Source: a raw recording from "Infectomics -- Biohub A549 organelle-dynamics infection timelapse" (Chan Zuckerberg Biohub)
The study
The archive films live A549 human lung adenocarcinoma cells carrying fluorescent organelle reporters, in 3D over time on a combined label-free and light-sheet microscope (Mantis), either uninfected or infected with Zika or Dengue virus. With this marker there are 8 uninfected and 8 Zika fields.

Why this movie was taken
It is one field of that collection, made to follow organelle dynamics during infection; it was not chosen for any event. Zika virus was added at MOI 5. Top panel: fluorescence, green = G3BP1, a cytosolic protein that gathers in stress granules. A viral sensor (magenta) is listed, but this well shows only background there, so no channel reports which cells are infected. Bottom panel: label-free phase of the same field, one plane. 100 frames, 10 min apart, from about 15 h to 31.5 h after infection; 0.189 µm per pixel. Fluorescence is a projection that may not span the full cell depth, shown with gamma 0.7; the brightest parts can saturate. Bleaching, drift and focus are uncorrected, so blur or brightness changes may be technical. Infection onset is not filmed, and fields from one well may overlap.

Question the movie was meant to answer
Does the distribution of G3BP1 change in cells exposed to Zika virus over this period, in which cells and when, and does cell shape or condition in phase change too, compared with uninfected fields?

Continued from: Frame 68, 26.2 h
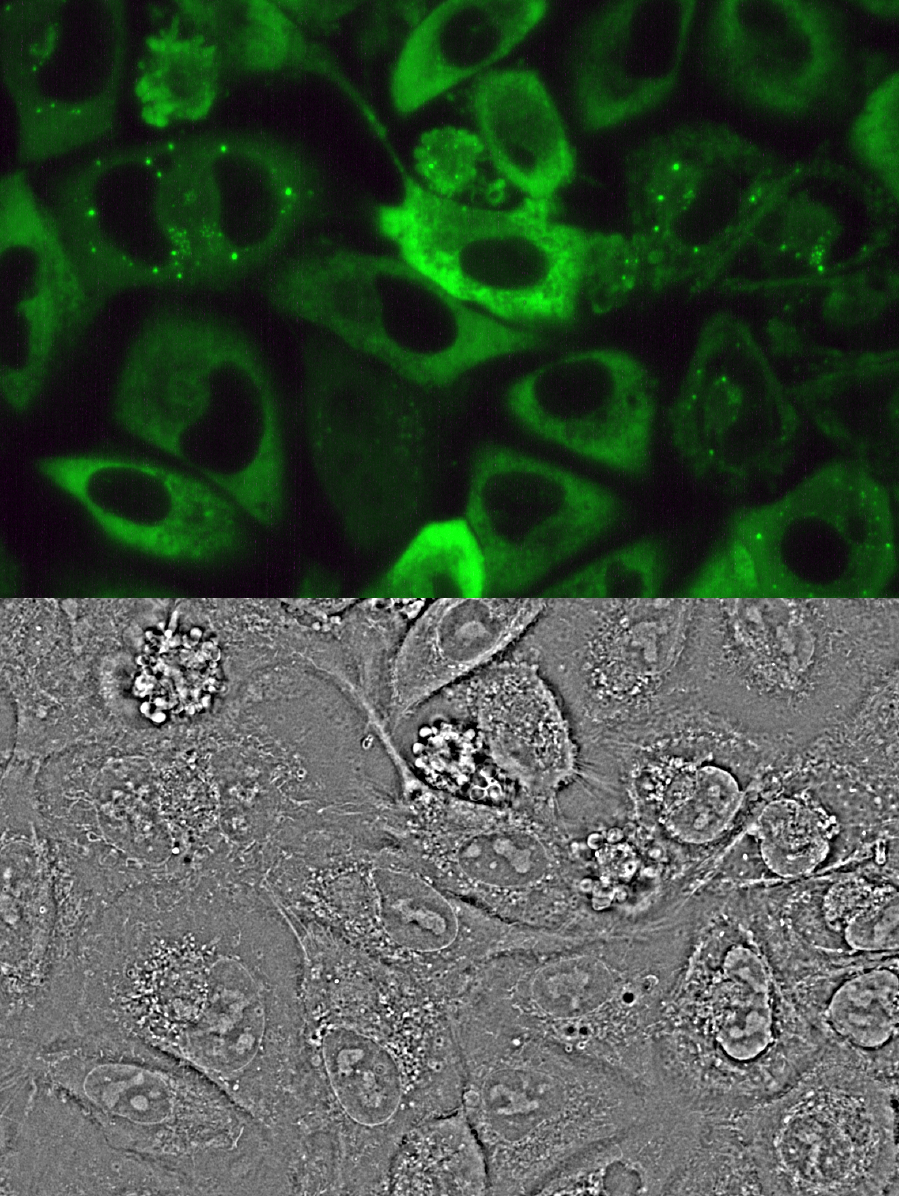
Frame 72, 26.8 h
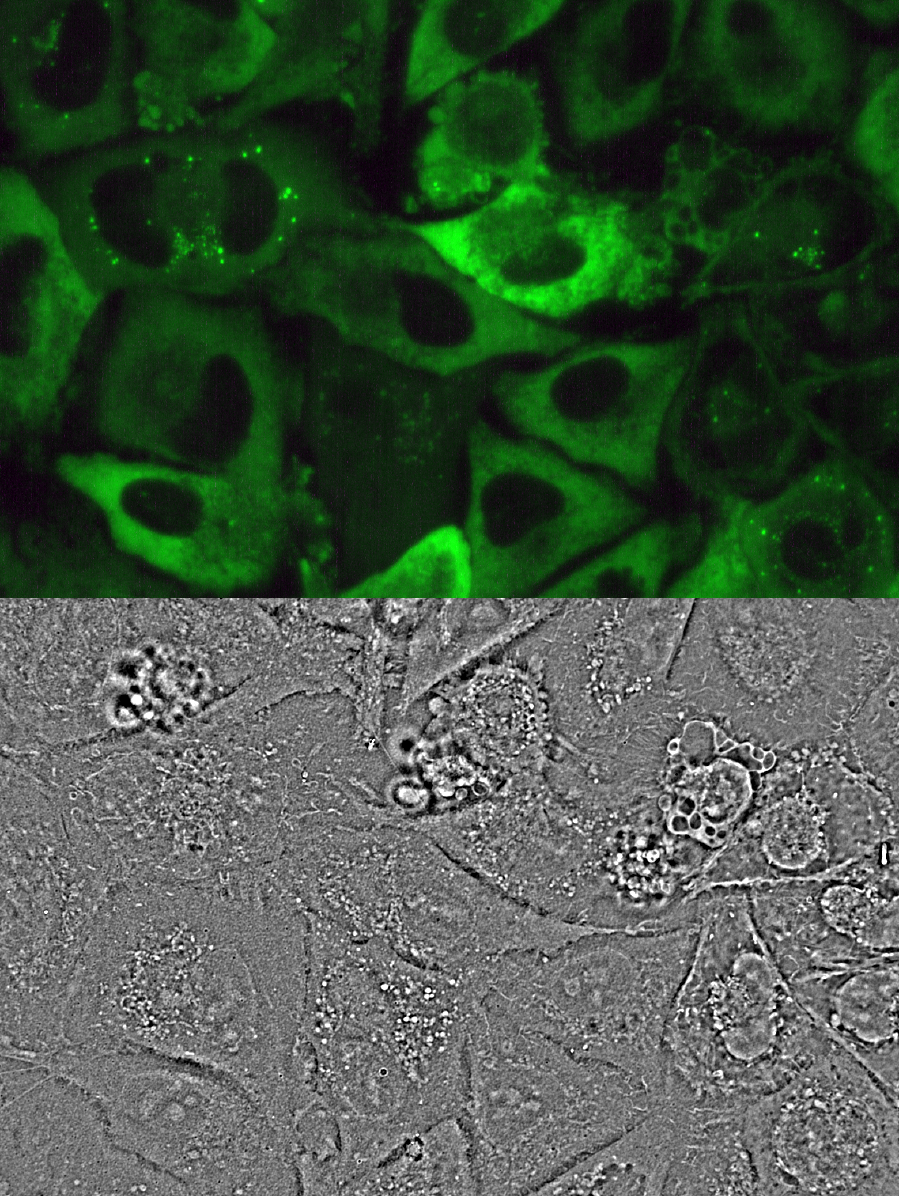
Another stressed cell is dying: the right-hand one that was probably the first to vacuolate and had then lost most of its swelling. It keeps G3BP1 granules around its nucleus to 26.3 h, and at 26.5 h it has fewer, while G3BP1-poor areas reappear toward its margins; it contracts with surface blebs by 26.7 h. By 26.8 h large clear bubbles surround its nucleus, with dim G3BP1 confined to thin rims and few or no distinct puncta. Losing its first vacuoles therefore did not rescue it. Such ballooning differs from the compact blebs of earlier deaths and raises the likelihood of membrane failure, but renewed vacuoles squeezing the cytosol, a paraptosis-like course or apoptosis becoming lytic could look alike.

The binucleate cell holds its granules beyond five hours without collapsing, so granules alone do not predict rapid death. The lower-right cell's puncta become more numerous, supporting new assembly. The dim central cell's fine specks overlie vesicles and sharpen as focus lowers, so they may not be granules.

The bright upper neighbour, which is not the strongly expressing cell that moved into its lower lobe, sheds its thin upper strand and extends a ragged margin toward the dead cell beside it, still granule-free.

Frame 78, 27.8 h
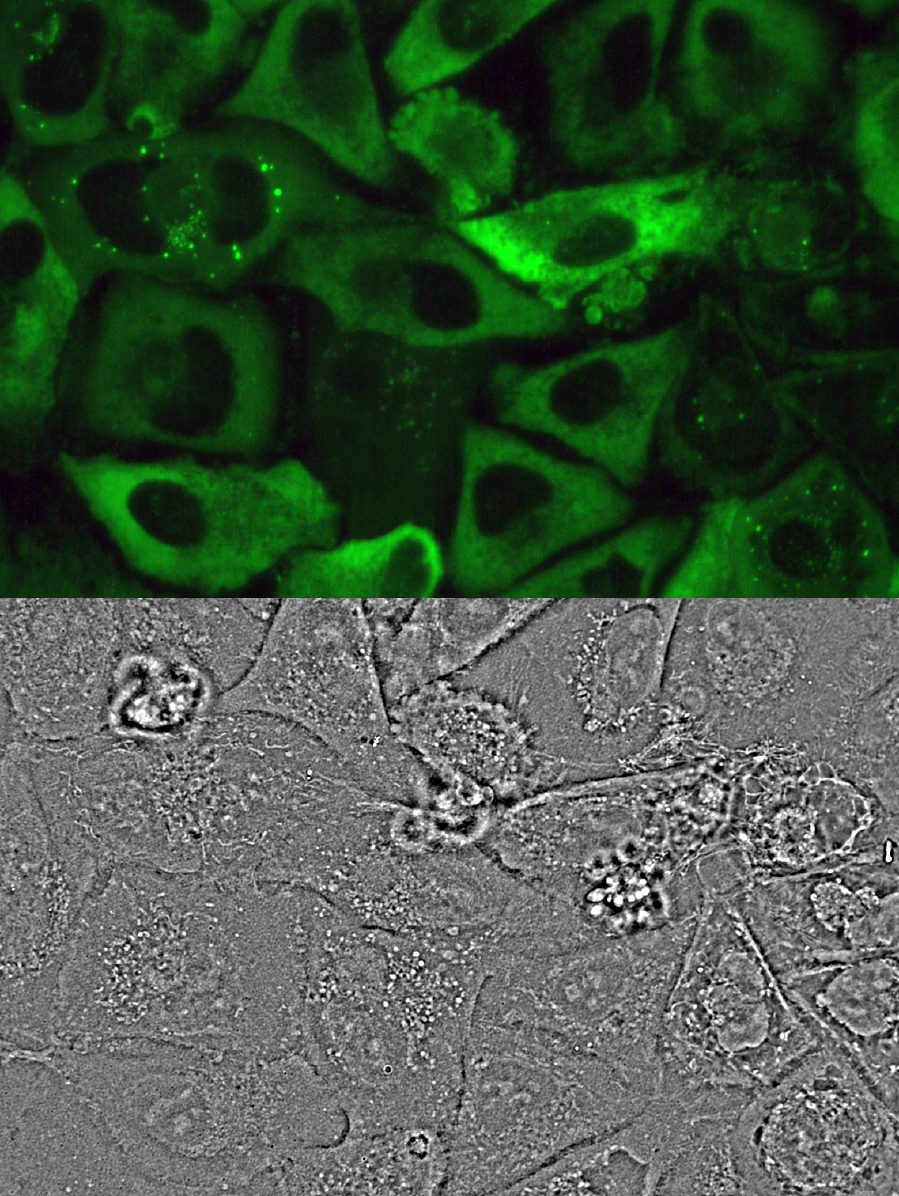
The dead cells are being broken down to remnants while living neighbours take over their space. The ballooned right-hand cell deflates into a ragged mass by 27.0 h and loses its G3BP1-lined bubbles by about 27.7 h, probably through rupture or shrinkage. The bright upper neighbour stretches across much of its site, still granule-free. Whether it crawls over, displaces or engulfs debris is unresolved; one blebbed, weakly G3BP1-containing remnant stays against its lower edge. The lower-left cell similarly advances a broad, ruffled front, probably actin-driven, so much of the sheet remains motile.

Stress continues at the right. The granule-bearing cell next to the dead one has large clear compartments around its nucleus by 27.8 h, while its clustered puncta dwindle to a few, so it may follow the same course, but it has not collapsed. The lower-right cell keeps its small puncta.

The binucleate cell keeps conspicuous granules near seven hours and remains spread. The upper rounded cell's scalloped margin keeps changing shape without collapse, so blebbing or ruffling there is not by itself death; a cell with a similarly beaded margin survives for hours in an uninfected field.

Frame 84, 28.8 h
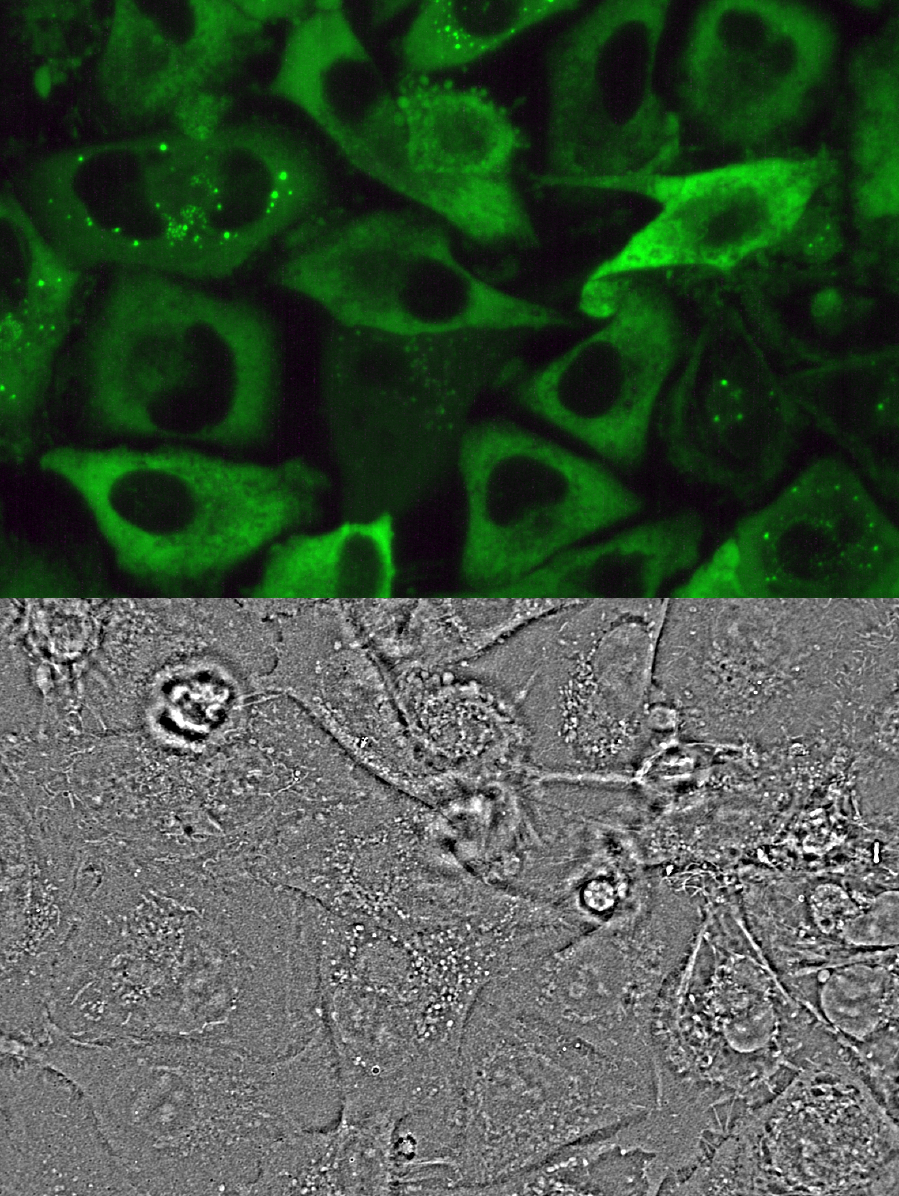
Stress is reaching more cells, while two already stressed cells are lost. The brightly expressing top-edge cell condenses puncta by 28.3 h and numerous bright ones by 28.8 h, and the left-edge cell gains distinct puncta from about 28.2 h. These are probably new stress granules, and both cells stay spread. The upper-left granule-bearing cell collapses by 28.2 h into ragged blebs and dim G3BP1 fragments. The granule-bearing right-hand cell with large clear compartments, which I suspected might fail, shrinks into a ragged mass by about 28.7 h, probably through membrane rupture or contraction.

The binucleate cell nevertheless keeps its granules near eight hours, so death timing varies widely.

Survivors keep moving: the upper triangular cell extends past the rounded cell toward the dead cell's remains, while the bright neighbour, still granule-free, withdraws its left end into a taper. That tip curls beside a small G3BP1-containing remnant; engulfment is possible, but contact or tail retraction could look the same.

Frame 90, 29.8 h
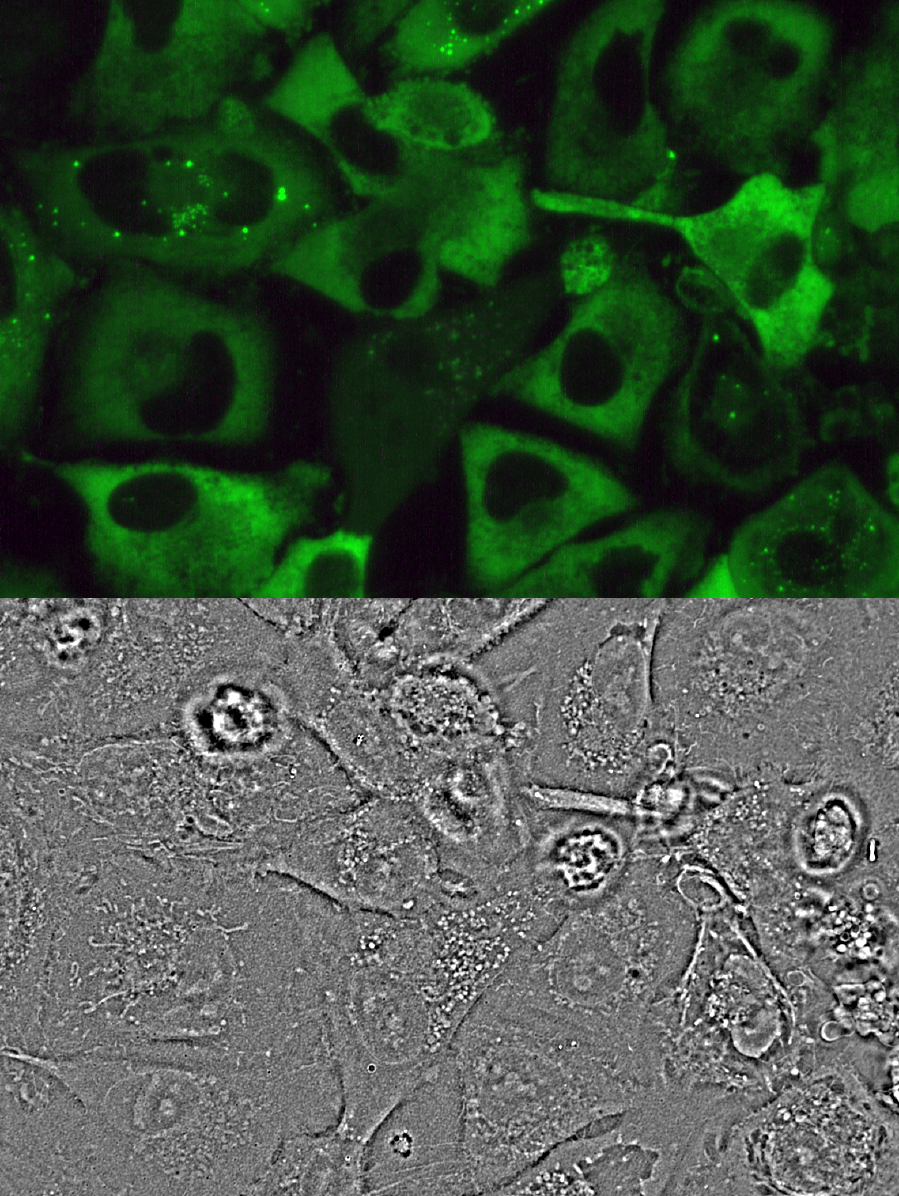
Survivors keep rearranging around the dead cells while death continues at the right edge. Two dim cells there are lost in turn: a vacuolated one, with broad clear compartments at 28.8 h, becomes a mottled, blebbed mass by about 29.2 h, and a darker, puncta-bearing cell just below it breaks into G3BP1-lined blebs by 29.7 h. Death in adjacent cells within half an hour suggests shared stress or a similar stage of infection, but the movie cannot separate these. Their teardrop-shaped neighbour stays attached, but its granules dwindle to two main bodies, and a clear compartment with a thin G3BP1 rim appears at its apex by 29.7 h. That could be a bleb or a displaced vacuole.

The bright neighbour pulls its lower-left tip away by 29.3 h and pushes a broad lobe toward the debris, still granule-free. It leaves the mottled G3BP1-containing remnant behind, so the engulfment I considered possible is not supported.

The central cell also withdraws its right tail by 29.3 h, and the dim cell below spreads into that gap, so its speckled cytoplasm remains motile.

The binucleate, top-edge and left-edge cells keep granules and stay spread, consistent with sustained stress without immediate collapse.

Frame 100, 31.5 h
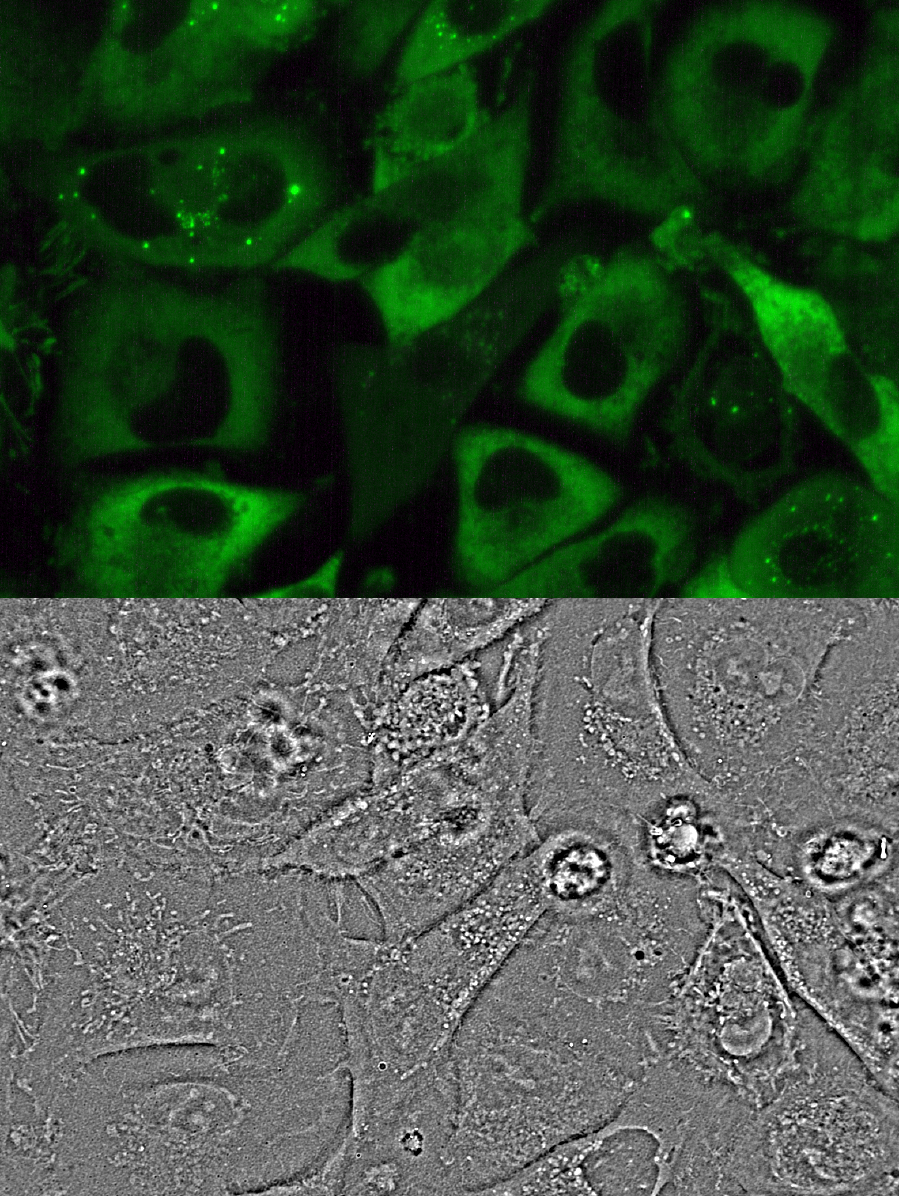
Stress and movement continue to the end. The bright neighbour loses its long arm: by 30.2 h the arm is a detached-looking spindle, joined to the cell by a thread at most, and by 30.3 h it is gone, leaving a small G3BP1-containing lobe and fragments beside the cell. Its cytoplasm may have been drawn back into the body or torn off and broken up; the 10-minute interval does not decide. The cell then elongates past its teardrop-shaped neighbour, its ragged tail reaching a debris cluster, still granule-free.

The left-edge cell largely disappears, leaving thin G3BP1-containing retraction fibres by 31.0 h. It has contracted or moved out of the field, and death is unresolved. The upper-left cell gains bright puncta, probably new stress granules. The teardrop-shaped cell loses its thin-rimmed apical compartment by about 30.3 h and keeps a few puncta, still attached.

The binucleate cell's granules have now lasted over ten hours. Across the movie, granules, vacuolation and death overlap without one fixed sequence, and many neighbours keep G3BP1 diffuse. Three uninfected fields from one well show no comparable rise in puncta, and two of them inspected directly show no large perinuclear vacuoles or blebbed corpses at the times sampled. Zika exposure is therefore the likely driver in the sheet as a whole, but nothing here shows which cells are infected.

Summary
G3BP1 is normally dissolved in the cytosol and kept out of nuclei. When translation stalls, it can condense with released mRNA into stress granules. At 15.0 h the fluorescence was too blurred to resolve granules. Early probable granules then came and went: one right-edge cell held them from 15.2 to about 15.8 h, and a strongly expressing cell from 16.3 to about 18.3 h. Clear compartments swelled around nuclei from about 18.3 h, mainly among right-hand cells. Longer-lasting granules formed in a binucleate cell by 21.0 h, and more cells followed from 21.8 h, some of them vacuolated. From 25.3 h, several stressed cells collapsed into blebs or ballooned, by apoptosis, lysis, paraptosis-like death or a mixture, leaving weakly G3BP1-containing debris. Meanwhile about four cells divided, finishing near 17, 19.7, 20.8 and 24.3 h, and survivors crept into vacated space. At 31.5 h, granule-bearing, diffuse and dead cells coexisted, so the sheet responded cell by cell.

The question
G3BP1 does redistribute, but only in a subset of cells: briefly in two cells before 19 h, then more widely and persistently after about 21 h. The 17.5 h frame shows the early condensate, while 22.5, 26.2 and 31.5 h show the later puncta. By one automatic count, compact puncta in the field rose from about 7–18 before 20.5 h to 74–147 after 23 h. Three uninfected fields stayed at about 3–35 throughout, while a Zika-exposed field in another well rose from about 20 to as many as 190. A second field of this well began high, near 150, dipped, then rose again, so early puncta vary between fields. Phase changes too: perinuclear vacuoles are clear at 22.5 h and blebbed remains at 26.2 h. Neither was seen at the sampled times in the two uninfected fields inspected directly, but both were in the other exposed well. Exposure is therefore the likely driver, with limits: the uninfected fields come from one well and may overlap, no signal here marks infected cells, onset was not filmed, and stress-granule identity was not tested. Notched nuclei cupping organelles are not a marker, because uninfected cells have them as well.

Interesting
First, granules and death are separable. The binucleate cell kept granules for over ten hours, whereas at least one cell died after vacuolating without clear granules. Persistent granules may reflect tolerated stress. I am confident of the pattern but not the meaning; caspase and translation reporters across many tracked cells would test it.

Second, vacuolation can reverse. Swelling largely disappeared in two right-hand cells by 24.7 and 25.5 h, yet the first later died. Compartments may drain or fuse outward while damage persists. In other work, Zika causes ER-derived vacuolation followed by paraptosis-like death (PMC6971992). Confidence is moderate; ER and lysosome markers with a fluid tracer would distinguish the routes.

Third, sister cells shared one fate. The two daughters of the cell that divided at 19.5 h vacuolated together near 22.7 h, formed granules within about ten minutes of each other at 23.2–23.3 h, and collapsed at 25.3 and 26.0 h. They may have inherited the same viral load or stress state. The lineage is clear, but one pair cannot exclude chance; comparing many sister pairs with unrelated neighbours, with a viral sensor, would test it.

